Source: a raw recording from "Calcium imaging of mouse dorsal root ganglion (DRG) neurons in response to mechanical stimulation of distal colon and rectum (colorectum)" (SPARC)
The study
The authors keep mouse colorectum, spinal nerves and DRGs (T12 to S1) connected ex vivo in warm Krebs solution, and image the ganglia while stimulating the colorectum mechanically (distension, mucosal shear) or chemically, to find which sensory neurons respond and in which ganglia they lie.

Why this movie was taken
It is one of many recordings in the collection. It shows the T13 DRG of mouse 20200910 (saline group). By the file name, the stimulus is graded colorectal distension (steps from 15 to 60 mmHg); onset times are not recorded. VGLUT2 sensory neurons express GCaMP6f (brighter when calcium rises). Widefield. Left: fluorescence as deposited, reduced in size. Right: the same field after alignment, showing each spot's rise over its baseline relative to its surroundings (black none, white 6%), lightly smoothed in space and time. It hides changes shared by the whole field; focus shifts, movement or debris can light it up, and rings or crescents during shifts are probably dust. One frame in 7 of 1225 was kept (175 frames), so brief events can be missed. No time stamps (complete recordings in this series last about 30 to 35 s); no known scale. Only a small share of a ganglion's neurons serve the colon, and the recording may be uneventful.

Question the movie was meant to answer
Do any neurons in this ganglion change calcium during colorectal distension, and if so, where and when?

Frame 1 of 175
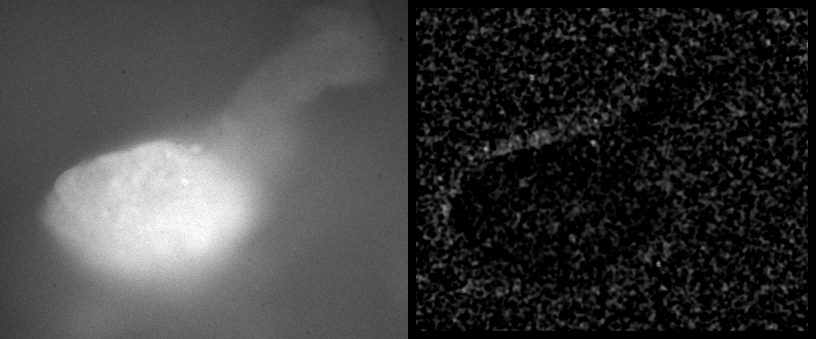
The T13 ganglion is at rest, with no neuron clearly raising its calcium. It is a compact oval of sensory cell bodies, and the paler strand leaving one end is probably spinal nerve or root carrying their axons. VGLUT2 neurons make GCaMP6f, so the packed somata glow strongly and the axon bundle faintly. A few rounded cell bodies can be made out near the sharper margin, while deeper ones blur together in widefield. Steady brightness reflects how much indicator a cell holds and its resting calcium, so a bright soma is not necessarily an active one.

In colonic afferents generally, stretch of the gut wall opens mechanically gated channels in the endings. Spikes travel to the ganglion and can invade the soma, where voltage-gated calcium channels open and GCaMP6f brightens within a fraction of a second, then decays more slowly. Thoracolumbar ganglia such as T13 receive splanchnic colonic fibres, but only from a small minority of their neurons. Graded distension asks which cells fire, and at what pressure.

The change map shows only scattered speckle inside the ganglion. The faint band along its margin follows the tissue edge rather than any soma, so slight movement probably explains it.

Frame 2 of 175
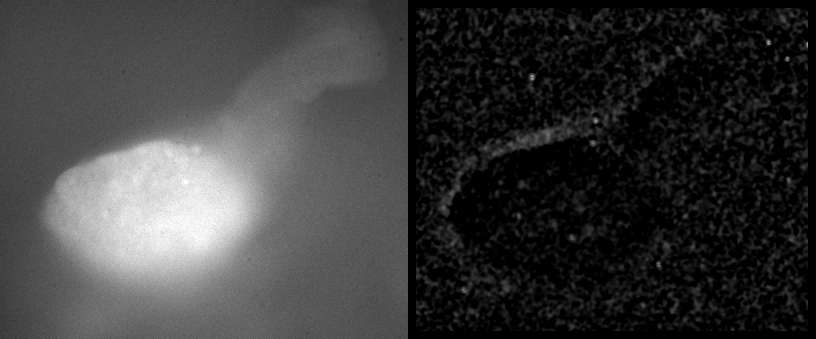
No neuron has visibly raised its calcium yet, and the T13 ganglion still looks at rest, with its somata as bright as before. A few faint specks inside the ganglion barely exceed the flicker, so I would not call any of them a response unless one brightens and holds its place.

The band along the sharper margin looks more continuous, running around the end of the ganglion and faintly on toward the nerve strand. A firing afferent should light up as a separate rounded cell body, and neighbouring somata would not be expected to rise together as one thin rim. The ganglion itself has not moved since the first frame and the rim is no stronger; it only stands out because the flicker around it is lower. The rim therefore marks a resting ganglion whose edge sits slightly away from its average position in the recording, and it says nothing yet about distension.

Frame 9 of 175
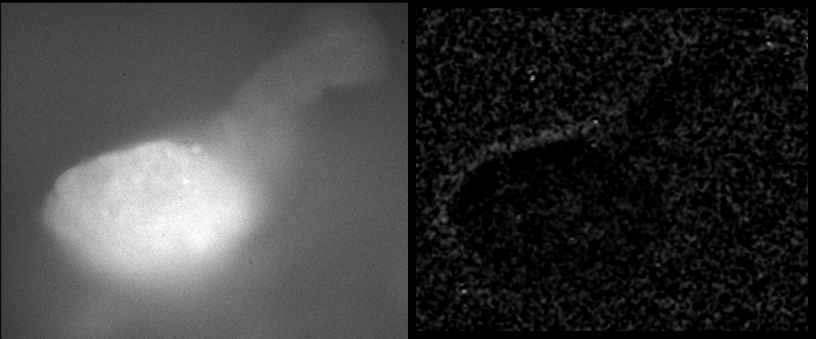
The T13 ganglion is pulled out of its resting position about a second and a half into the recording, and no sensory neuron answers with a calcium rise. After staying still, the tissue begins to shift at frame 8 and has moved most of the way by frame 9, as the rim along the sharper margin weakens. Two other distension recordings of this ganglion shift at the same point, as expected if an automated stimulus does the pulling. The first distension step, nominally 15 mmHg, has therefore probably begun to fill the colorectum and tug the ganglion through its nerve, although no pressure record confirms it.

No rounded soma stands out at this onset. The specks near the middle of the ganglion are not cells: they shift with the spots out in the bath, as dust on the optics would when the tissue moves and is realigned. A low-threshold colonic afferent could fire already at this pressure, but it is too early in the step to judge.

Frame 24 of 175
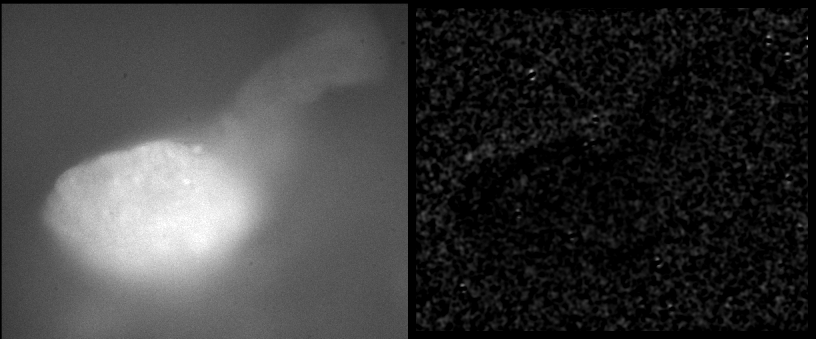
The T13 ganglion is held in its displaced position for roughly another three seconds, probably by a maintained first distension step, and no sensory neuron brightens as a separate, rounded soma. A low-threshold muscular afferent would be expected to fire during such a hold. Its absence suggests that no readily visible soma here is driven strongly at this pressure; sparse firing or a responding cell deep in the blur could still be missed.

The rim along the sharper margin keeps about half its starting strength, with some flicker, and the displacement holds with only a slight creep. The texture of the superficial somata stays equally crisp, which argues against a large focus change. Small paired specks inside the ganglion match pairs outside the tissue, where there are no neurons, so they are dust displaced relative to the tissue.

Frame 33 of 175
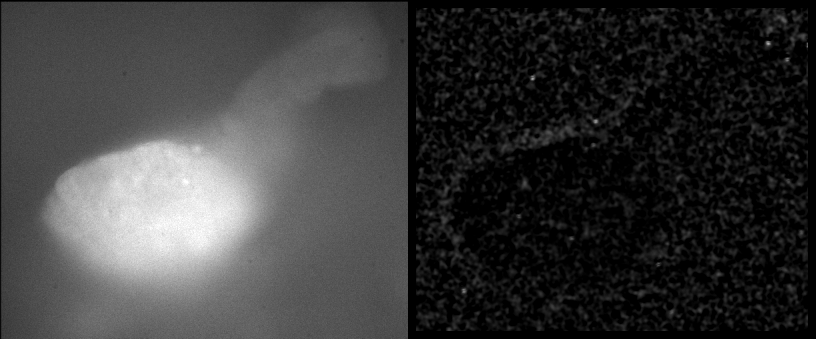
The T13 ganglion is released from its first pull near the end of this interval, with no clear calcium response on the way. The displacement holds for about another 1.5 s, then roughly halves within two frames around frames 32 and 33. The hold has lasted a little over four seconds, close to the 5 s distension steps this preparation was given in earlier work (PMC6513768), so the colorectum is probably deflating. At the same moment the rim brightens into a continuous line toward the nerve strand and the dust pairs collapse into single spots, all as expected if the tissue returns toward rest.

One spot is worth following. A faint, rounded patch about the size of a soma, set in from the sharper margin, strengthens slightly during the later part of the hold to well under one percent. Unlike the dust it is not paired, so it could be a weakly firing afferent, but the change is very small, and a bright soma that shifts or refocuses as the tissue moves would look similar.

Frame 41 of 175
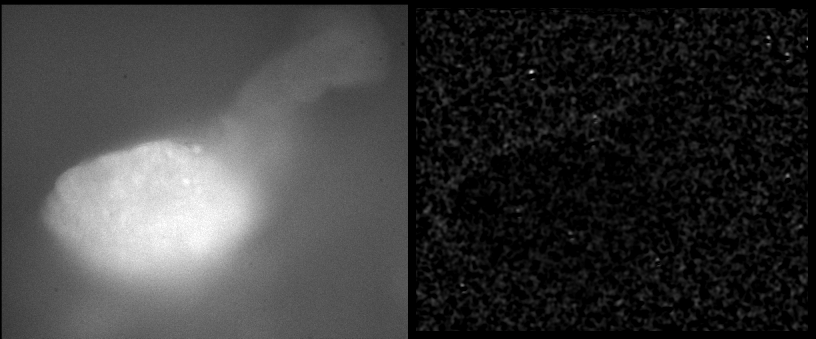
The T13 ganglion comes fully back to rest and is then pulled again, farther than before, probably by the second distension step, nominally 30 mmHg. It reaches its starting position at frames 36 to 39, where the rim stays visible, then jumps at frames 40 and 41. The rim drops to a trace as the dust spots inside and outside the tissue split back into pairs. Two other distension recordings of this ganglion jump at the same frames, which favours pull from the stimulated gut over chance nudging by bath flow.

No sensory neuron answers convincingly at this onset. The faint soma-sized patch set in from the sharper margin fades and is lost as the tissue is pulled away. Its brightness in the recorded fluorescence is highest while the ganglion sits at rest and falls with the displacement, which is what a shifting bright soma would do, and the opposite of an afferent excited by distension.

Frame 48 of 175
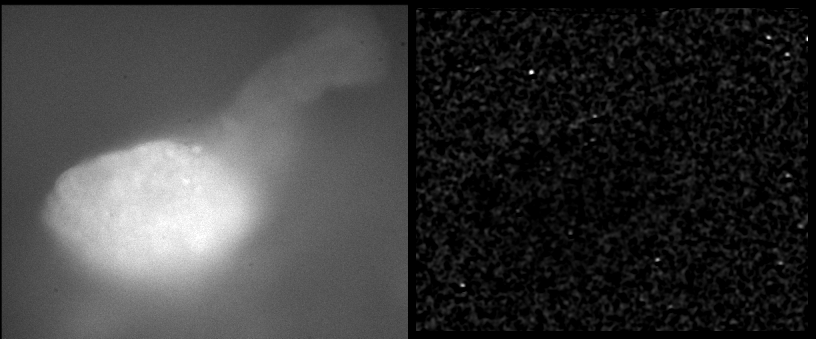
No sensory neuron in the T13 ganglion shows a calcium rise over roughly the first 1.3 seconds of what is probably the second distension step. The ganglion is held displaced rather than relaxed. Its rim looks faint because this position is close to the one used as its baseline, with only a thin streak where the margin meets the nerve strand.

The soma-sized patch I had been following does not return, and the brighter somata near the sharper margin keep their steady glow. Spots that persist inside the tissue behave like those out in the bath, so they are dust.

With the tissue steady and the flicker relatively low over bright tissue, a sustained rise of a few percent in a superficial soma should show. In splanchnic nerves, which serve this level, most colonic afferents have high thresholds or are insensitive to stretch, and low-threshold muscular fibres are few (PMC6288476). Silence early in a modest step is therefore not surprising; deeper cells remain uncertain.

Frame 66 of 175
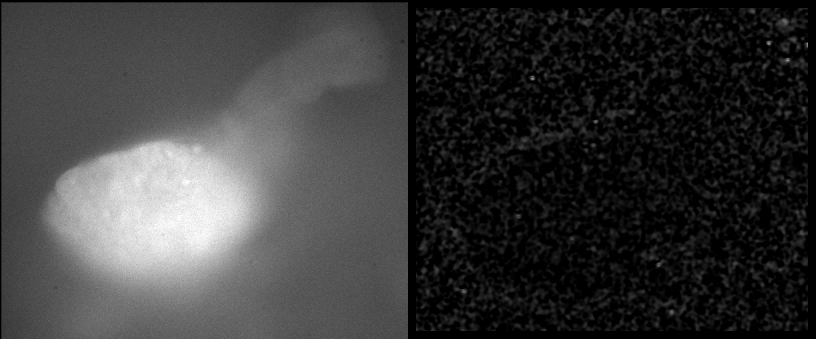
The T13 ganglion's sensory neurons stay quiet through the rest of the second hold, roughly another three seconds: no soma brightens and holds its rise, and the earlier candidate patch does not return. The tissue barely moves while it is held, so the silence is informative. A sustained rise of a few percent in a superficial soma should have stood out. If this is the second distension step, it recruits no readily detectable colonic afferent in this focal plane, although brief or deep signals could be missed.

The hold ends at frame 65, about 24 frames after it began and as long as the first. The ganglion swings back toward rest, a faint, diffuse band reappears along the sharper margin toward the nerve strand, and the spots in the bath and over the tissue dim or break up together. Firing neurons would not change in step with dust outside the ganglion. The band contains no separate rounded soma, so it marks the release rather than a response.

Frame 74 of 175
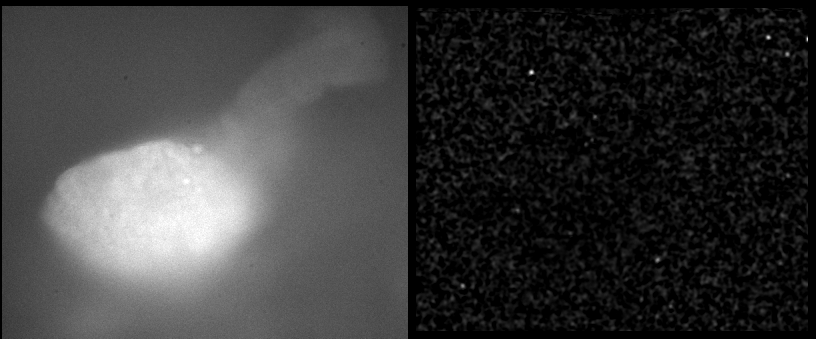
The T13 ganglion rests for about a second and is then pulled away a third time, farther again, without any sensory neuron brightening at the onset. The diffuse band on the sharper margin, which marks the resting position, persists until the tissue jumps at frames 73 and 74 and then drops to almost nothing. Dust spots dim and split at the same step, then reappear as single points, including those in the bath.

The ganglion has moved away from rest rather than settled, and the band vanishes because the displaced position is closer to its baseline. Each pull has been larger than the one before, as expected if rising pressure steps stretch the gut and drag the nerve; this one would be nominally 45 mmHg. That graded sequence recurs at nearly identical frames in two other recordings of the ganglion. GCaMP6f signals in a group of somata would decay cell by cell, so the band's abrupt loss is mechanical, and no soma response is left behind.

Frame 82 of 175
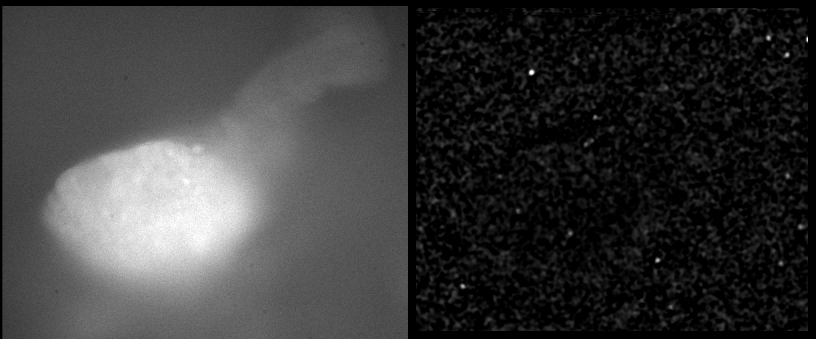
The T13 ganglion's sensory neurons show no clear response during roughly the first one and a half seconds of the third hold. At the pole opposite the nerve strand, one soma-sized site, set in from the edge, has become slightly brighter than its surroundings. The gain is under one percent and close to the flicker, too little to call a calcium rise yet. Point-like spots over the ganglion sharpen, but spots out in the bath do so too, so they are dust.

Within the blurred end of the ganglion, below where the nerve strand leaves, a diffuse patch wider than a superficial soma hovers just above the flicker. It strengthened when the ganglion was pulled, and similar haze lines the blurred border farther round. A deep, out-of-focus afferent could give such a haze, but a rounded tissue displaced as a whole explains it better.

A faint dark strip now lines the outside of the sharper margin, so the tissue edge has passed beyond its baseline position. That is mechanical and says nothing by itself about firing.

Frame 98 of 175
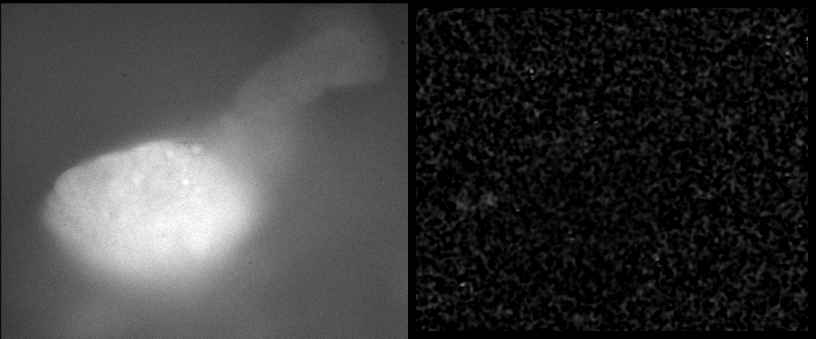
One sensory neuron, or a tight cluster, in the T13 ganglion is probably raising its calcium weakly at the end opposite the nerve strand. Over roughly three seconds a soma-sized patch just inside that pole climbs out of the flicker, is clear by about frame 90 and holds its place. Its gain over the neighbouring tissue approaches 1.5 percent, far above any other site measured in the ganglion's interior. It climbs while the tissue is held steady in its third, probably 45 mmHg, pull, so displacement does not explain it. The climb takes seconds, though, and a burst of spikes would lift GCaMP6f within a fraction of a second. Slowly accumulating firing, a non-spike calcium rise or a slow creep in focus would fit better.

A fainter patch closer to the edge joins it late. When the hold ends at the last frame, dust breaks up and the dark strip disappears, yet both patches remain, so they are fixed to the tissue. The edge patch is harder to trust because small movements of the border change its brightness.

The haze near the nerve end fades with the release, which marks it as displacement rather than a deep response.

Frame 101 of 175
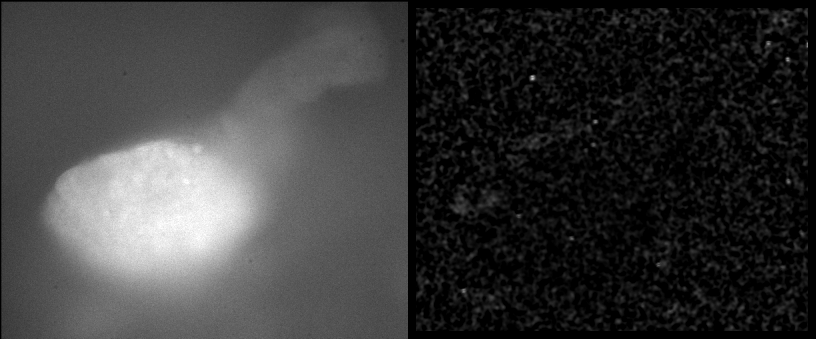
The two weak patches at the ganglion's far pole persist for another half second as the T13 ganglion returns toward rest, which strengthens the case for a local calcium rise in one or two cells. The tissue is back near the position it held between the second and third pulls. Neither patch was evident there then, yet both are present now. A change of in-plane position therefore cannot explain them, although a slow refocusing of this pole could.

The inner patch keeps nearly the same strength, slightly under one percent on the change map. The one nearer the edge strengthens until it matches or exceeds it, but its gain coincides with the edge swinging back and should not be counted as added firing. The faint, broad band over the margin toward the nerve strand and the dust gathering back into points mark the same return.

If the pulls report distension, the pressure has probably fallen. The inner signal has not fallen with it, so it is not tightly locked to the stimulus.

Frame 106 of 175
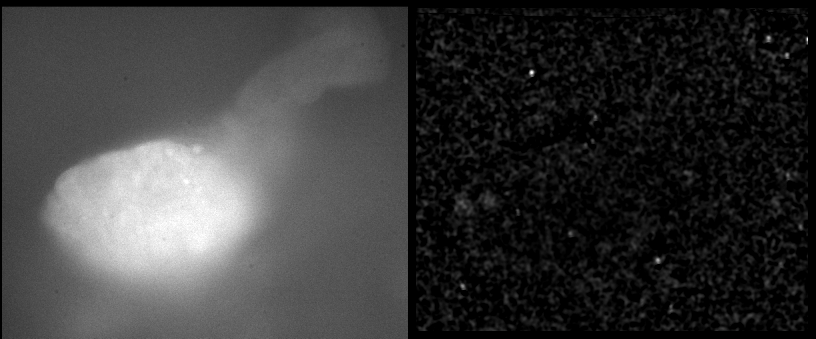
The inner candidate neuron at the T13 ganglion's far pole holds its weak signal for roughly another second, through rest and into a fourth pull. Its patch neither climbs nor decays, while the outer one dims to little more than half its strength and then returns as the tissue jumps at frame 106. The two therefore behave differently and need not share a cause.

The inner signal's indifference to the ganglion's position favours a real local change, such as a lasting calcium rise, over displacement. It equally shows no added firing at the onset of the new pull. The outer patch regains strength at the same step that turns the band along the sharper margin into a dark strip, so movement of bright tissue at the edge may account for part of its return.

The fourth pull is already the largest so far, as expected if the top distension step, nominally 60 mmHg, has begun. No other soma brightens.

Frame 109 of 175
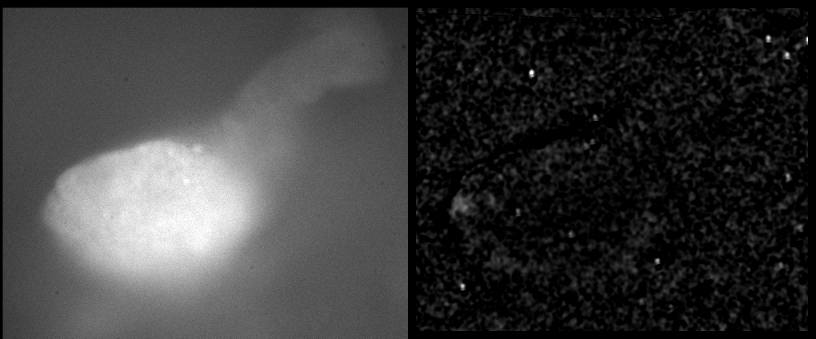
The outer of the two candidate neurons at the T13 ganglion's far pole brightens as the fourth and largest pull takes hold, which could be a response to strong distension or an effect of the pull itself. Over roughly half a second its patch rises from about 1 to 1.7 percent, spreads to the tissue edge and partly merges with the inner one, then levels off. The inner patch does not share the gain and ends faint and uneven.

The displacement grows over the same frames. The dark strip along the sharper margin deepens and extends around to this pole, while a faint haze appears along the opposite, blurred side. Loss outside one border with gain inside the other is what a shifted bright, rounded tissue would give. A colonic afferent recruited at this pressure could lie beneath it, since the patch is stronger and more compact than the haze. Another recording of this ganglion, probably at a different depth, undergoes the same pull without a comparable patch here, so movement alone does not guarantee one.

A change of the patch while the displacement holds steady would favour calcium.

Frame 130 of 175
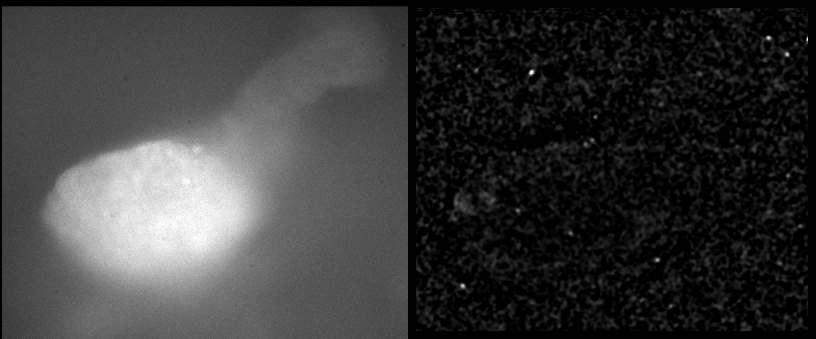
The two candidate neurons at the T13 ganglion's far pole stay raised through the rest of the fourth hold, roughly four seconds, but neither produces a clear calcium transient. The outer patch falls from about 1.7 to 0.7 percent by frame 123, recovers to about 1.5 percent, and ends only modestly stronger than its neighbour. The displacement stays almost constant meanwhile, so in-plane movement of the whole ganglion does not drive this swing. Fluctuating firing in one afferent could, and so could small changes of tilt or focus at the edge.

The inner patch stays near 0.8 to 1 percent throughout. Maintained firing during a held distension could look like this, although splanchnic muscular afferents, the kind expected at this level, adapt faster than pelvic ones (PMC6288476), and this signal was already present before the pull.

At frame 130 the hold ends after about 24 frames, matching the earlier ones. The dark strip and the haze on the blurred side lose much of their strength, yet both patches remain. The rest of the ganglion stays quiet.

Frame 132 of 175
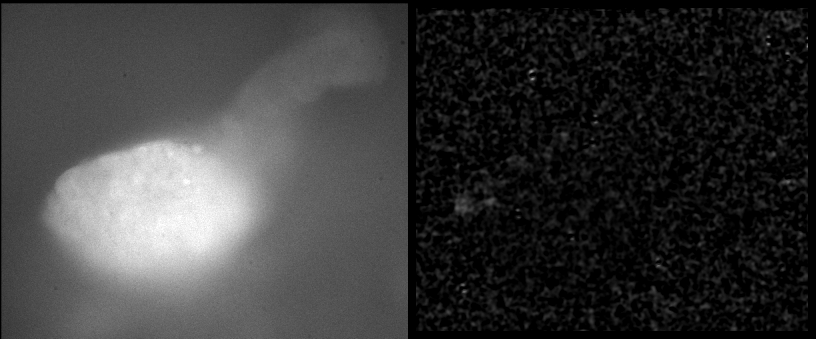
The two candidate neurons at the T13 ganglion's far pole survive the release from the fourth pull, holding weak signals for roughly another 0.4 seconds. The outer patch stays near 1.2 percent, and the inner one remains beside it, slightly fainter and less even by the end.

The ganglion is swinging back toward rest meanwhile, having already lost about half its displacement. The dust spots over tissue and bath split into pairs, and the last of the dark strip outside the sharper margin disappears. If the pull reports distension, the pressure is now falling. GCaMP6f in a cell that has just stopped firing could still be decaying, so persistence over 0.4 seconds is compatible with an afferent response, as it is with a tilt or focus change that outlasts the movement.

Two fainter smudges appear just inside the sharper margin in the final frame. They barely exceed the flicker and arrive with the release, so I would not count them as newly recruited neurons.

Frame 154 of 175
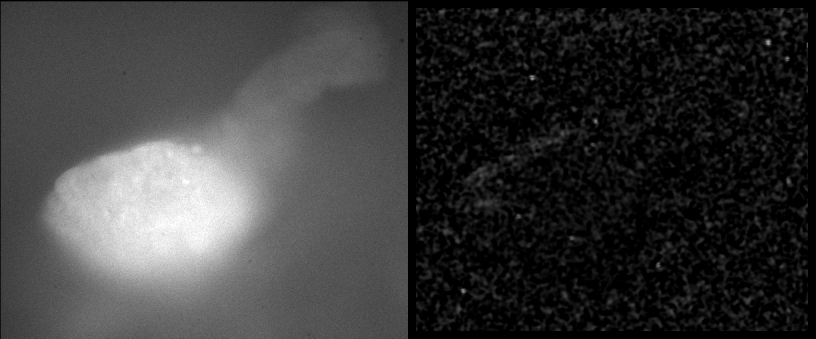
The two candidate neurons at the T13 ganglion's far pole part ways over roughly four seconds after the fourth pull: the outer signal decays, while the inner one persists. The outer patch falls from about 1.2 percent to under 0.5 percent by about frame 143 and merges with haze along the edge. A calcium signal fading after strong distension could do this, but the tissue is still creeping back toward rest and the border is changing, so the decay cannot be assigned to an afferent. GCaMP6f should also fade within a fixed soma, not spread into its surroundings.

The inner patch is less distinct because haze now surrounds it, but its strength stays near 0.8 percent. It remains about one percent brighter than the tissue around it, slightly less than during the fourth hold. A signal that outlasts the likely end of the stimulus by seconds is not a simple distension response. It could be a slow or spontaneous calcium elevation, or a slow local refocusing.

Dust pairs collapse into points early on, and a thin band rebuilds along the sharper margin as the ganglion settles, taking in the two smudges I declined to count. Nothing elsewhere responds.

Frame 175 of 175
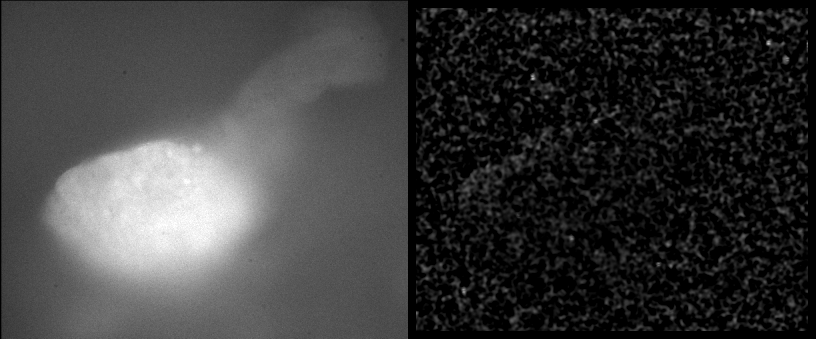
The T13 ganglion reaches the end of the recording, roughly four seconds later, at an almost steady resting position, with one local signal still raised and no unambiguous distension response. The inner candidate at the far pole looks grainy and is flanked by the marginal band, but its strength does not fade: it stays about 0.8 percent on the change map and a little over one percent above its surroundings. In the last frame the smudge sinks into stronger grain, probably because less smoothing is possible there, so this is not calcium decay.

Over the whole movie this site, probably one soma or a tight cluster, shows the most convincing local rise. It climbed slowly during the third pull and stayed up through release, the fourth pull and the final rest. That makes in-plane movement an unlikely cause but also argues against firing driven step by step by pressure; slow refocusing is not excluded. The outer candidate rose with the fourth pull and fell after it, but lies on a moving edge. Other superficial somata show no sustained rise, which fits the scarcity of colonic afferents in a ganglion. Brief or deep responses could be missed.

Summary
In this preparation, stretch of the colorectum can excite afferent endings. Their spikes travel to the DRG, and calcium entering an invaded soma brightens GCaMP6f. The T13 ganglion showed no unambiguous response of this kind, but it carried a mechanical trace of the stimulus. It was pulled away from rest four times, at about frames 8 to 31, 40 to 64, 73 to 97 and 105 to 129, each time farther (roughly 1.5 to 2 s, 7 to 8 s, 13 to 15 s and 19 to 21 s for the starts, assuming a 30 to 35 s recording). Two other distension recordings of this ganglion show the same four graded pulls within a frame or so. They are therefore probably the 15, 30, 45 and 60 mmHg steps tugging the nerve, close to the 5 s steps described for this preparation (PMC6513768).

No soma rose clearly in the first two pulls; an early soma-sized patch (about 6 s) followed the tissue's position. During the third, a soma-sized site at the pole opposite the nerve strand climbed slowly to about 1.5 percent above its surroundings. It stayed up through the release and the fourth pull, and was still about one percent up at the end. A second patch, on the edge of the same pole, peaked near frame 109 at about 1.7 percent, fluctuated, and faded within about 3 s of the fourth release.

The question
The movie answers this only partly. One site, probably one neuron or a tight cluster, shows a real local brightening from about frame 90. It rose while the tissue was held still, stands far above any other site measured in the ganglion's interior, and is absent in frames 66 to 72 but present in frames 99 to 104 at a similar tissue position. In-plane movement does not explain it; slow refocusing could. It did not fall with release or rise with the fourth pull, so it is not shown to be driven by distension. The edge patch follows the fourth pull more closely, as a high-threshold afferent might, but it lies where movement changes brightness most. In another recording of the same ganglion, probably at a different depth, one soma rose by about 3 percent during the second and third pulls, so a distension-related rise of that size would have been recognised here. Other superficial somata were quiet throughout. Brief, weaker or deep signals could be missed, and no pressure record confirms the step times.

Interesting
1. The ganglion itself appears to report the stimulus: four pulls of increasing size, held for about 24 frames each. I am confident of the movement and its repetition, and fairly confident that distension causes it. A gut contraction locked to the stimulus, or pressure acting through the bath, could contribute. Synchronised pressure and gut video, with the nerve anchored or cut, would test this.

2. The inner site's rise is slow and lasting. It could be accumulating spikes, a spontaneous or non-spike calcium elevation, or slow focus creep. In another recording a small spot at the same place dimmed slowly during the early steps and stayed low, which favours a slow change not tied to pressure. Confidence in a local change is moderate, and in a distension response low. Repeated distension, a sham run without pressure and a calcium-insensitive reference fluorophore would help.

3. Most visible somata show no lasting rise. Splanchnic colonic afferents are often high-threshold, rapidly adapting or mechanically insensitive (PMC6288476), and few neurons here serve the colon, so silence at the surface is unsurprising. I am moderately sure of the silence, but not of its reason. Electrical stimulation of the nerve would test responsiveness, and colonic tracing with confocal imaging would identify the relevant cells.

